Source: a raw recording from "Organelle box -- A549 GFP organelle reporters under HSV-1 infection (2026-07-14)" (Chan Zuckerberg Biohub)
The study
Live A549 human lung adenocarcinoma cells, each well carrying one GFP-tagged organelle marker, are left uninfected or given mCherry-tagged herpes simplex virus 1 (HSV-1) at MOI 3 and imaged every 3 hours on a spinning-disk confocal.

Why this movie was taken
It is one of 32 infected fields (wells C5, D5) filmed with this marker, alongside 18 uninfected fields (A5, B5). Nobody chose it for what it shows, so it may be uneventful. Four panels show one field. Top left: GFP-tagged PNPLA2, a marker for lipid droplets, as a maximum projection that may not span the cells' whole depth. Top right: label-free phase, one plane. Bottom left: the virus's mCherry, which fills infected cells, one plane. Bottom right: Hoechst (DNA), one plane. There are only 6 frames, at 0, 3, 6, 9, 12 and 15 h after virus was added; cells can move, divide or detach unseen between them. Scale 0.351 µm per pixel. Fluorescence is shown at fixed contrast with gamma 0.7, and the brightest parts can saturate. Bleaching, drift and focus are not corrected.

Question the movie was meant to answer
Do the PNPLA2 reporter's pattern, cell shape, nuclear DNA stain and viral mCherry signal change over 15 h after virus addition, and if so when and in which cells?

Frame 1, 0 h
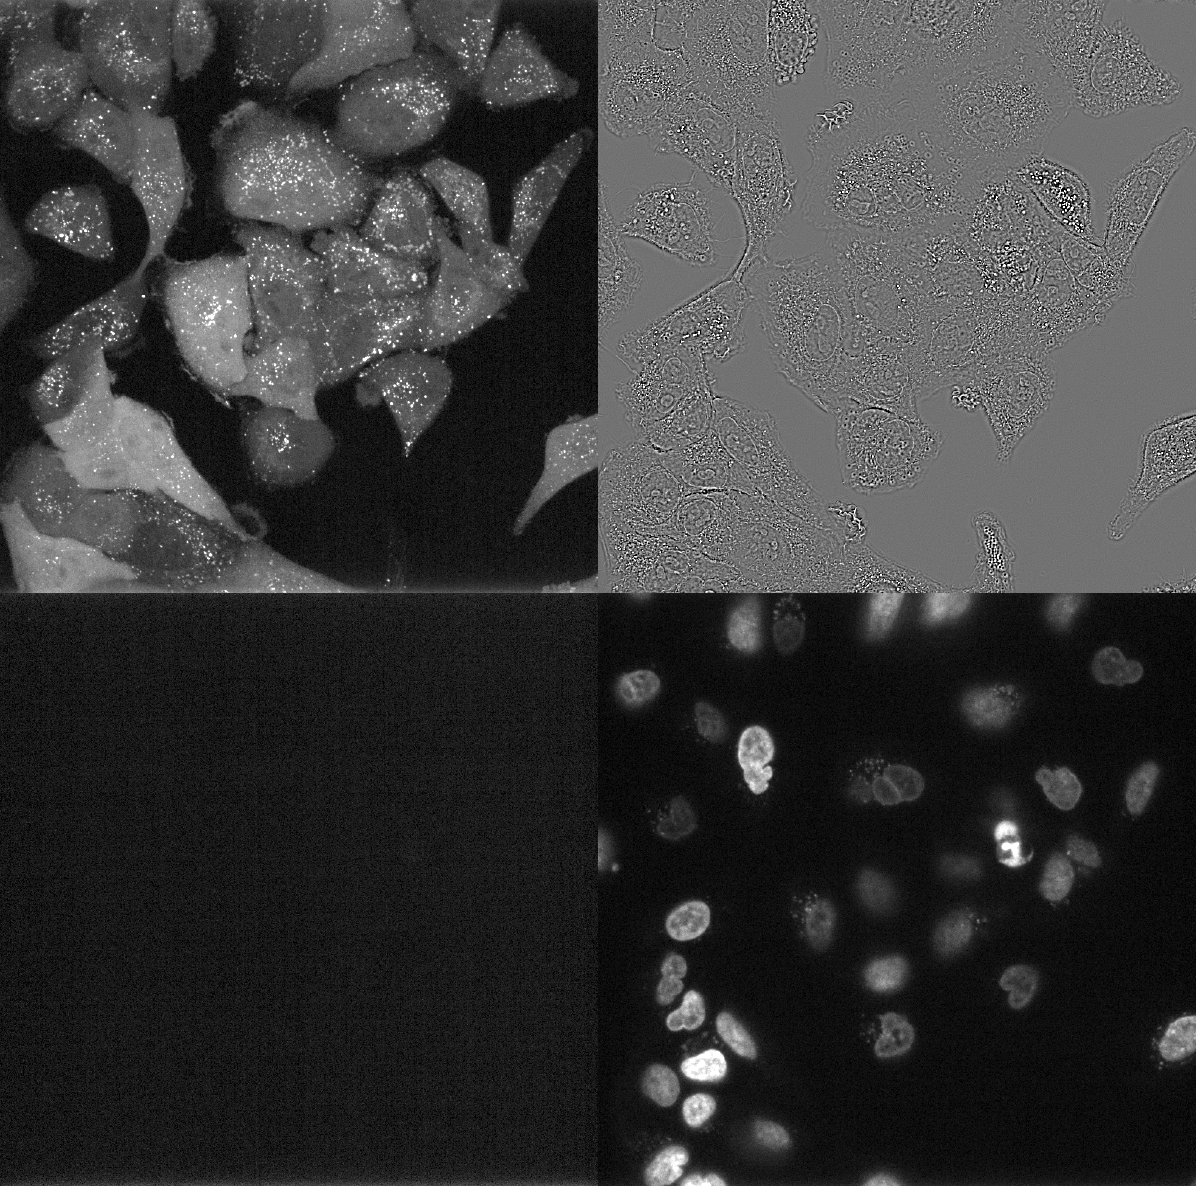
A549 cells, an epithelial line with alveolar type II-like features, store neutral lipid in droplets, and PNPLA2 (ATGL) is the lipase that sits on droplet surfaces and starts breaking down triglyceride, releasing fatty acids for fuel, membranes and signalling. HSV-1 delivers its genome to the nucleus, where it is known to switch on its genes in a cascade, replicate its DNA and push host chromatin aside. The experiment asks whether that takeover also changes the droplet reporter and the cell's shape.

At 0 h no cell shows viral mCherry above background, as expected before viral genes have had time to be expressed; this says nothing yet about which cells virus has entered. Most cells are spread and attached, in a loose patch with gaps. PNPLA2 marks many small puncta, probably droplets, over a diffuse cytosolic pool, and the balance differs between neighbours: some cells are mostly diffuse, others densely punctate, probably reflecting uneven reporter expression and lipid load.

Nuclei are mostly smooth ovals, but several are lobed or paired, and one is intensely condensed and fragmented, probably dying or perhaps dividing. Small Hoechst specks beside some nuclei may be dye held in acidic organelles. These irregularities were present before infection could have caused them, so they are the baseline.

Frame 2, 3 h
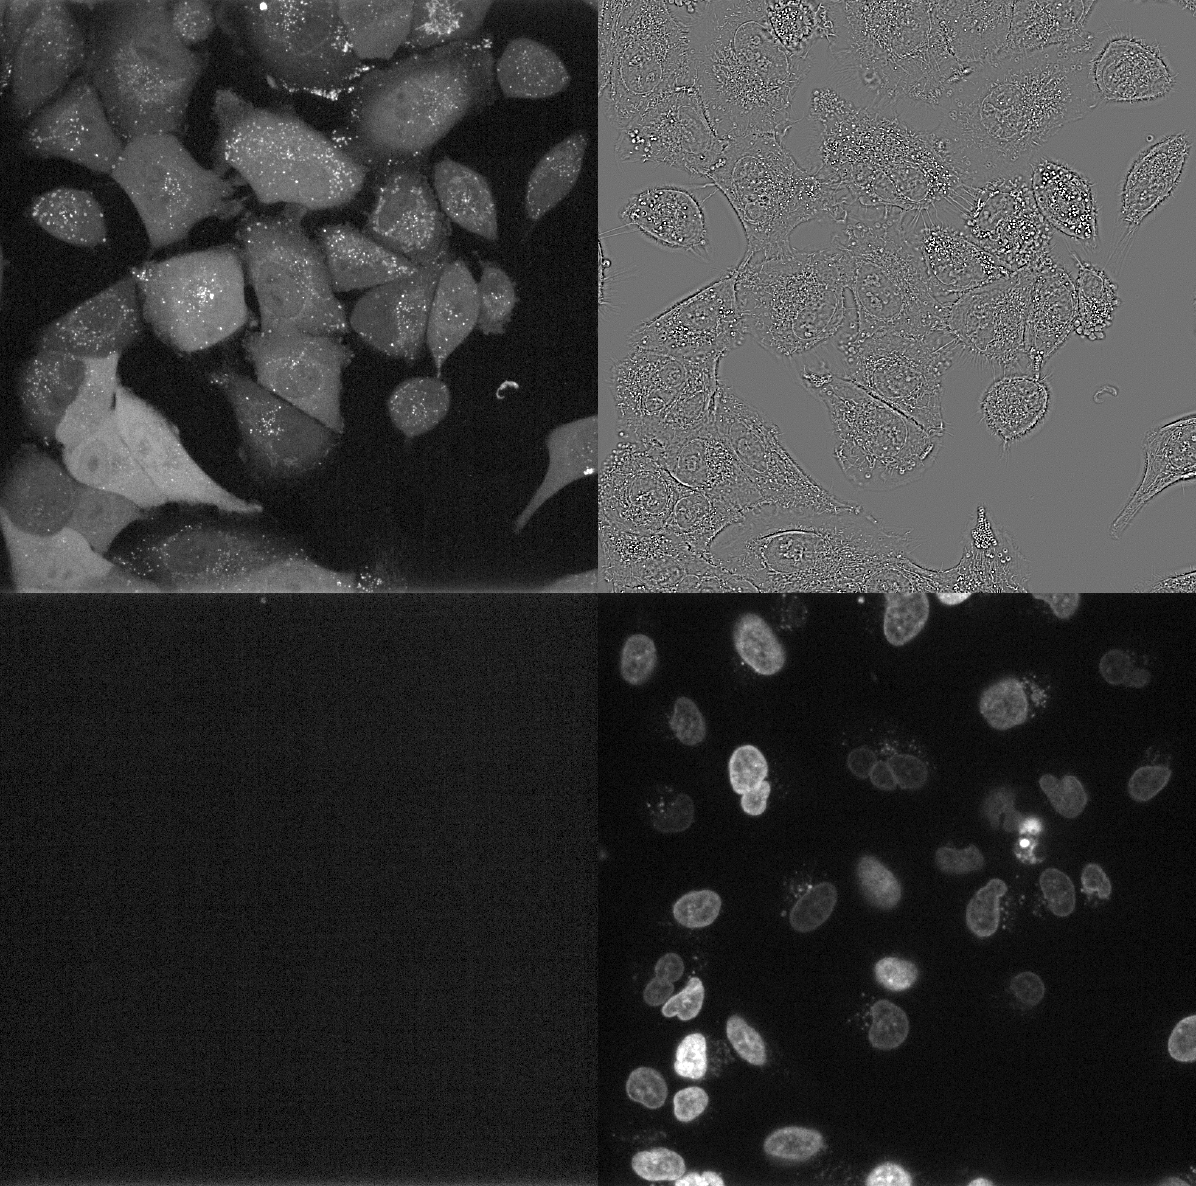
Viral gene expression has still not produced detectable mCherry in any cell at 3 h. Incoming genomes could already be in nuclei and early viral genes active, since a fluorescent reporter has to accumulate and mature before it shows.

The cells themselves are moving and reshaping. The central patch has loosened, with gaps opening between neighbours; the teardrop-shaped cell below it has drawn in its tail and rounded, while the cell at its upper left has lost its thin neck and become a broad polygon with a ragged edge. The area the cells cover has hardly changed, so ordinary A549 motility could explain this as well as early infection.

PNPLA2 puncta are dimmer in many cells and the bright ones are about 40% sparser, while the diffuse pool persists. That could mean shrinking droplets or less reporter on them, but uninfected fields of the same experiment lose bright puncta over their first intervals too, so the virus is not needed to explain it; bleaching or recovery from handling are likelier.

Most nuclei remain smooth ovals without obvious chromatin displacement. The condensed nucleus has become a cluster of bright fragments, favouring death over division.

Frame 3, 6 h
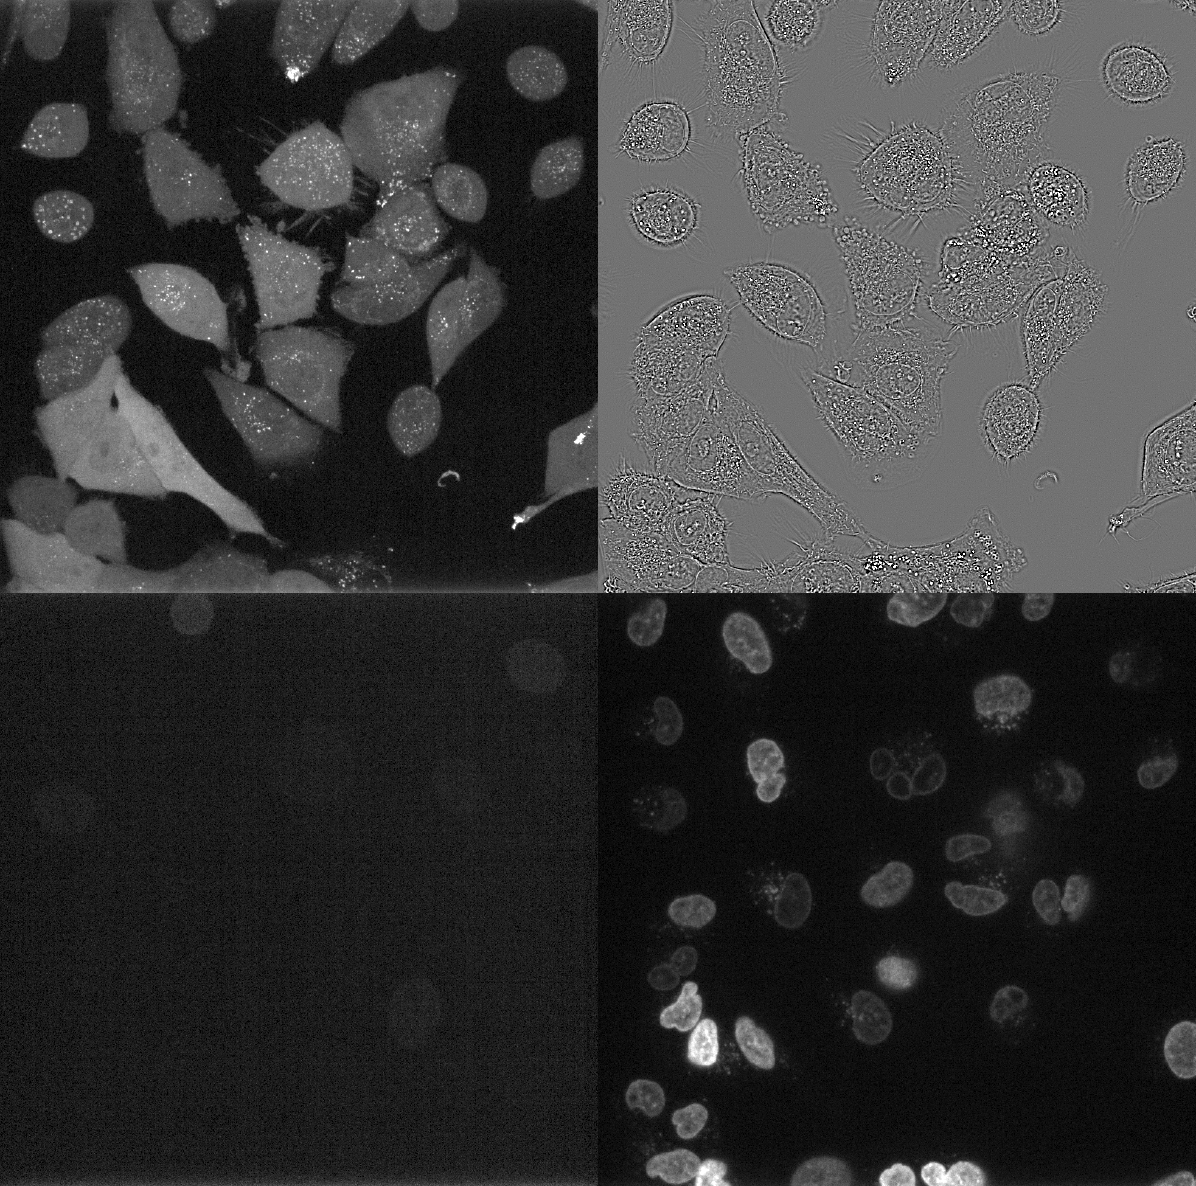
Viral gene expression has become detectable: faint mCherry fills a few compact, rounded cells, clearest at the top edge and upper right, weaker in the isolated left cell, the one below the central patch and a small oval cell at the patch's right. It is fainter still in the large contracted upper-central cell. Most spread cells, including the diffuse-PNPLA2 group at lower left, remain near background. Rounded cells are thicker, which could make weak signal easier to see in one plane.

Many cells are pulling in their margins, and the area they cover has dropped by about a quarter since 3 h. The upper-central cell has contracted, leaving radial retraction fibres, and the bright square cell has become a narrow spindle. Uninfected fields do the opposite, spreading or holding their area, so this is probably a response to the virus, which is known to disrupt actin and adhesion. Cells without clear mCherry retract too, so shape may change before the reporter shows.

Several rounded cells' nuclei now have patchy Hoechst with dark regions, and the upper-central cell's three nuclei are dim with outlined edges, possibly early chromatin displacement by viral replication compartments, though a focus change could mimic this. PNPLA2 still marks puncta: coarse and sparse in the left rounded cell, finer and scattered in the contracted central one, so there is no uniform droplet response. The fragmented nucleus is no longer resolved.

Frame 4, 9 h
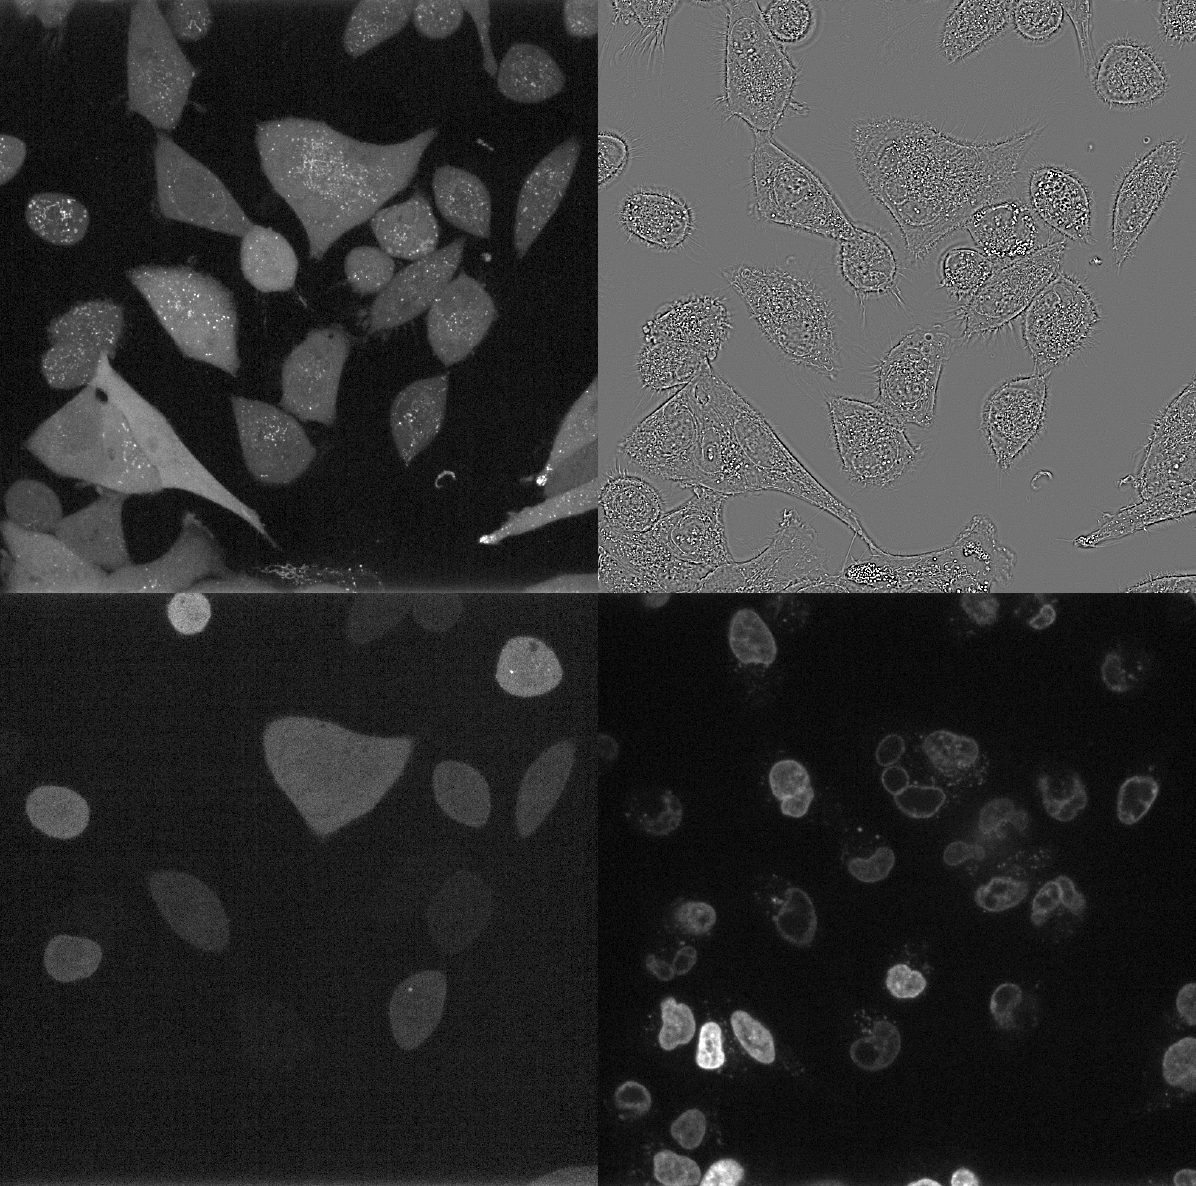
HSV-1 gene expression has risen sharply, with mCherry now clear in about thirteen cells and barely detectable in a few more, among them the lower-central cell and the upper partner of the left pair. The cells that were faintly positive at 6 h, at the top edge, upper right and left, are among the brightest, while most spread cells at lower left remain near background. This staggered onset probably reflects differences in when each cell began expressing the virus; even at MOI 5, onset is known to differ between cells by more than 3 h (PMC5671993).

Many mCherry-positive cells' nuclei now have a dim interior and a Hoechst-bright rim, consistent with replication compartments pushing chromatin outward; the sharp rims strengthen the 6 h reading. Most lower-left nuclei stay brightly and more evenly stained, but one rounded mCherry-negative cell there has a rim too.

The contracted multinucleate central cell and its upper-right neighbour now appear as one large cell with four nuclear profiles and even mCherry and PNPLA2. Only the multinucleate partner was faintly mCherry-positive at 6 h, and its three nuclei are rimmed while the neighbour's is still filled, as expected if an infected cell fused with a less advanced one. HSV-1 glycoproteins can fuse cells, so this is probably fusion, though it happened between frames.

PNPLA2 puncta form chains or threads in the fused-looking and left cells, perhaps aligned droplets or reporter on another membrane, although droplets moving during projection could streak. A bottom-edge cell without clear mCherry shows similar threads.

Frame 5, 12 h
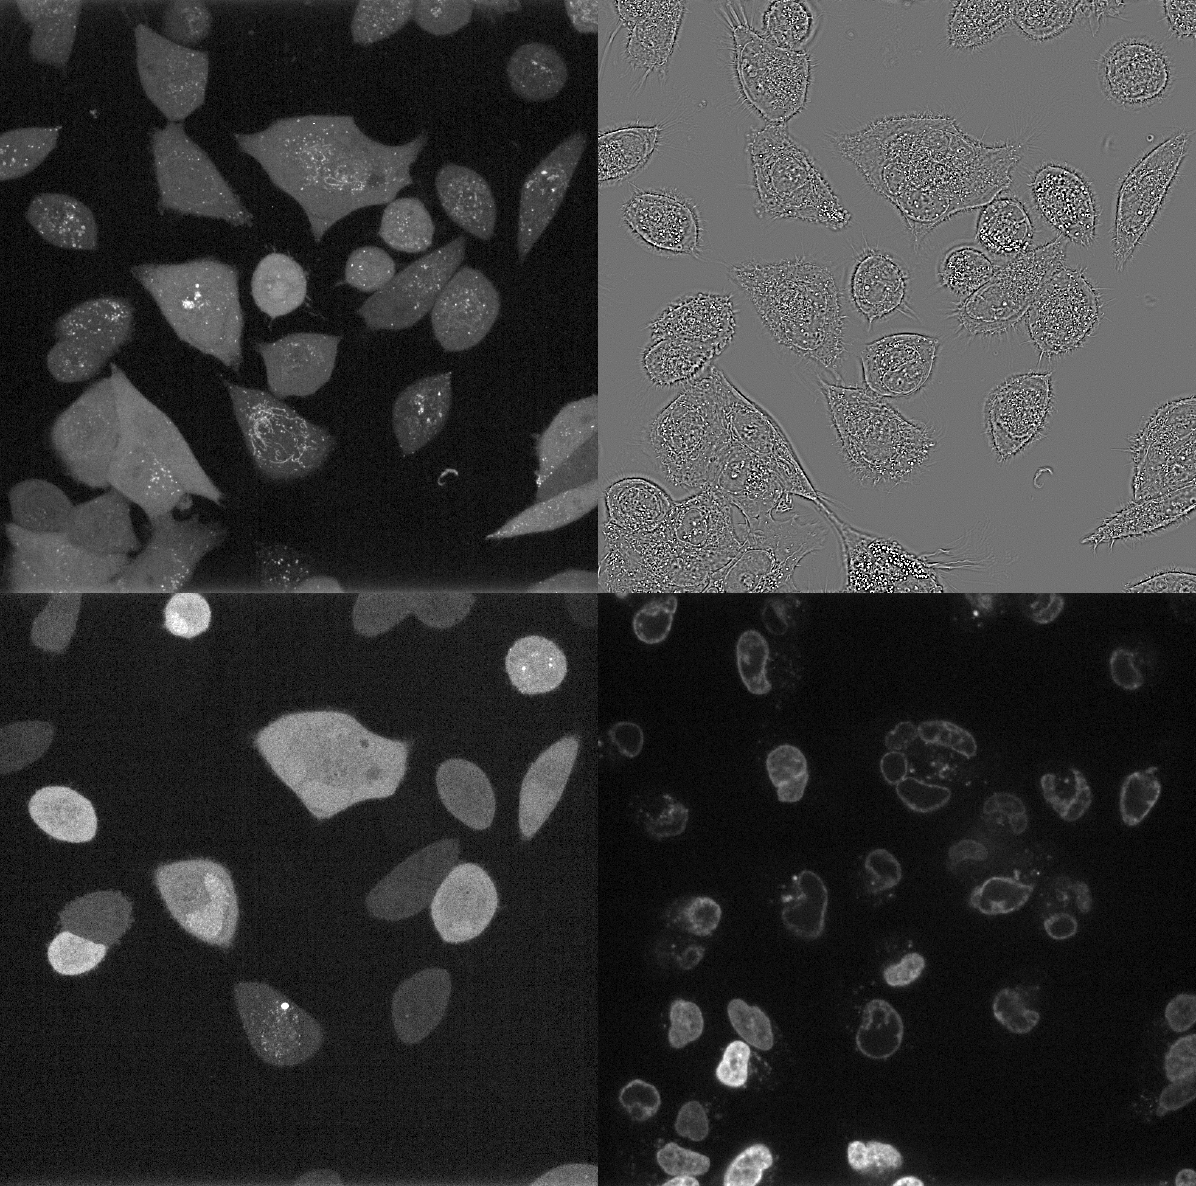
HSV-1 gene expression is both intensifying and reaching more cells. mCherry has brightened in most positive cells, least in the lower-right spindle cell, and has climbed from barely detectable at 9 h in the lower-central cell, the elongated cell of the right-hand cluster and the upper partner of the left pair. A cell at the top-left edge has gone from background to clearly positive. These could be slower first infections or early spread. The left pair keeps a sharp bright/dim boundary, so its membranes still separate the cytoplasm, whereas the multinucleate cell remains evenly filled and its fourth nucleus, filled at 9 h, has now marginated as well, supporting fusion.

The lower-central cell's nucleus has become a large oval with a thin Hoechst rim, while its PNPLA2 has gone from puncta to a curving network around and over that nucleus. Motion streaking now seems less likely; the reporter may be following a membrane network or aligned droplets. The mCherry-negative bottom-edge cell has lost its threads for puncta, so threads are not permanent. Three uninfected fields show no such networks, so they may accompany infection even in cells whose mCherry has not appeared.

The left-central cell has gathered PNPLA2 into a few large bodies beside its indented nucleus, which appears enriched in mCherry. Most lower-left cells remain mCherry-negative.

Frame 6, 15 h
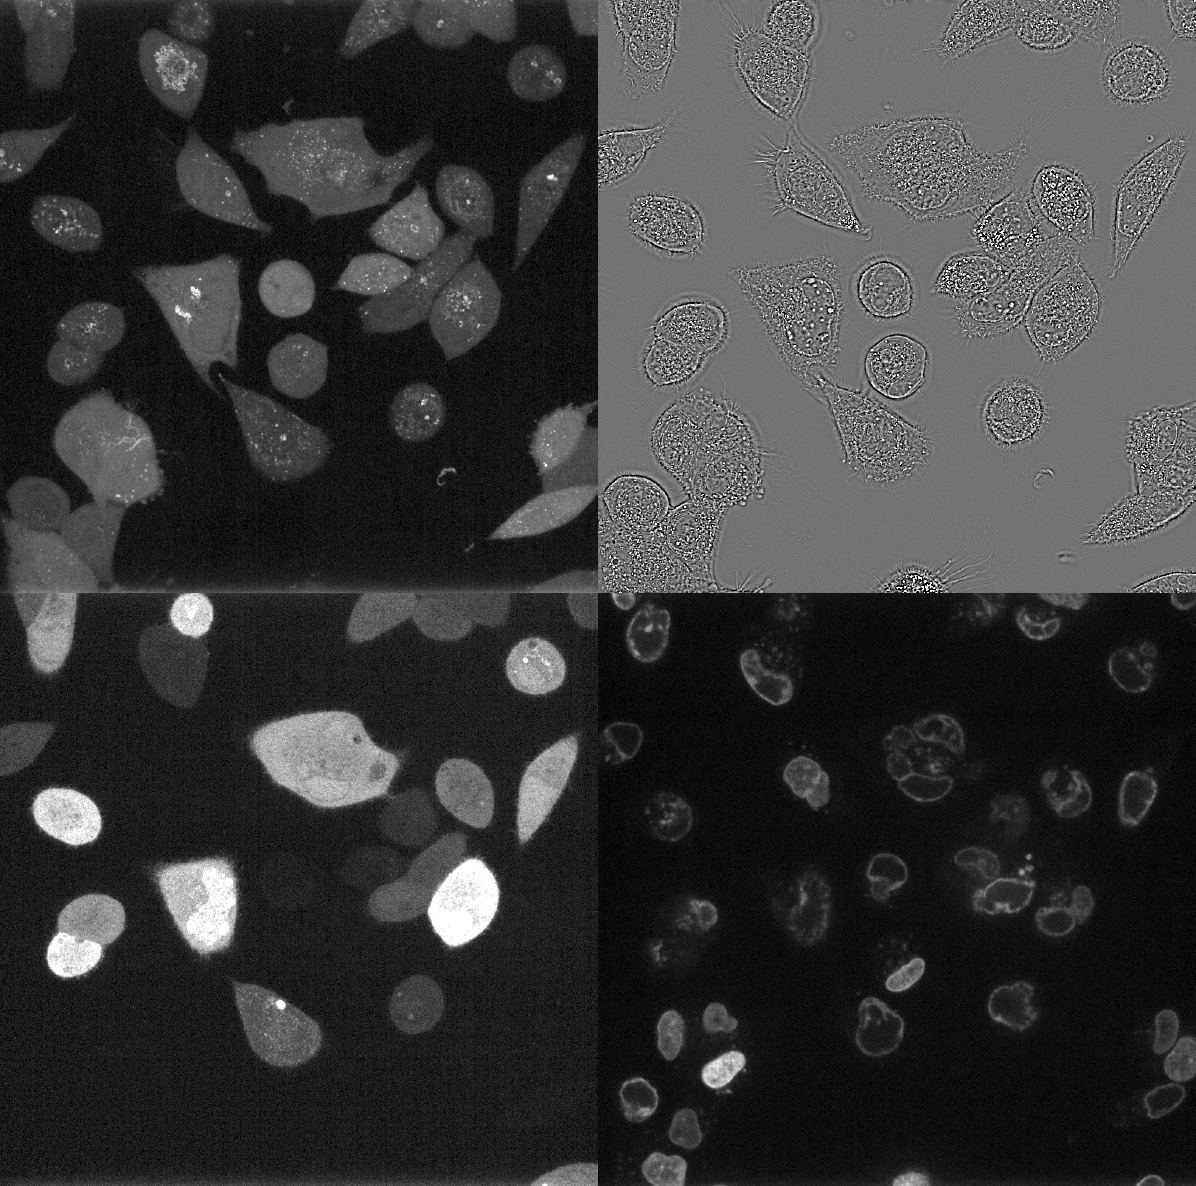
HSV-1 expression keeps rising in established cells and is starting in others. mCherry has brightened strongly in the top-left cell and the right-hand cluster's rounded cell, and is now faint but clear in the upper-left polygonal cell and that cluster's two small cells. These late starters could be slow first infections or spread; most lower-left cells remain negative.

Nuclear change does not track mCherry exactly: the round central cell has barely detectable mCherry, yet its Hoechst is pushed into a rim and crescent. Reporter signal may therefore lag nuclear remodelling. The left-central cell is further along: its continuous rim has given way to broken, patchy Hoechst while mCherry fills its nucleus, perhaps a late stage or a shift in focus.

The upper-left cell has gathered PNPLA2 into a dense cluster in the bay of its indented, rimmed nucleus as mCherry appears, over the Hoechst specks there; this is the usual site of the centrosome, Golgi and lysosomes, so droplets or reporter may be collecting there. The lower-central cell's network has reverted to puncta, and threads now appear in an mCherry-negative lower-left cell with unrimmed nuclei, so threads do not require visible viral expression.

Shape also diverges: the lower-right spindle cell has rounded, but the cluster's two small cells have spread while becoming positive. The lower-left sheet contracts without mCherry, so in this exposed well rounding does not track the reporter.

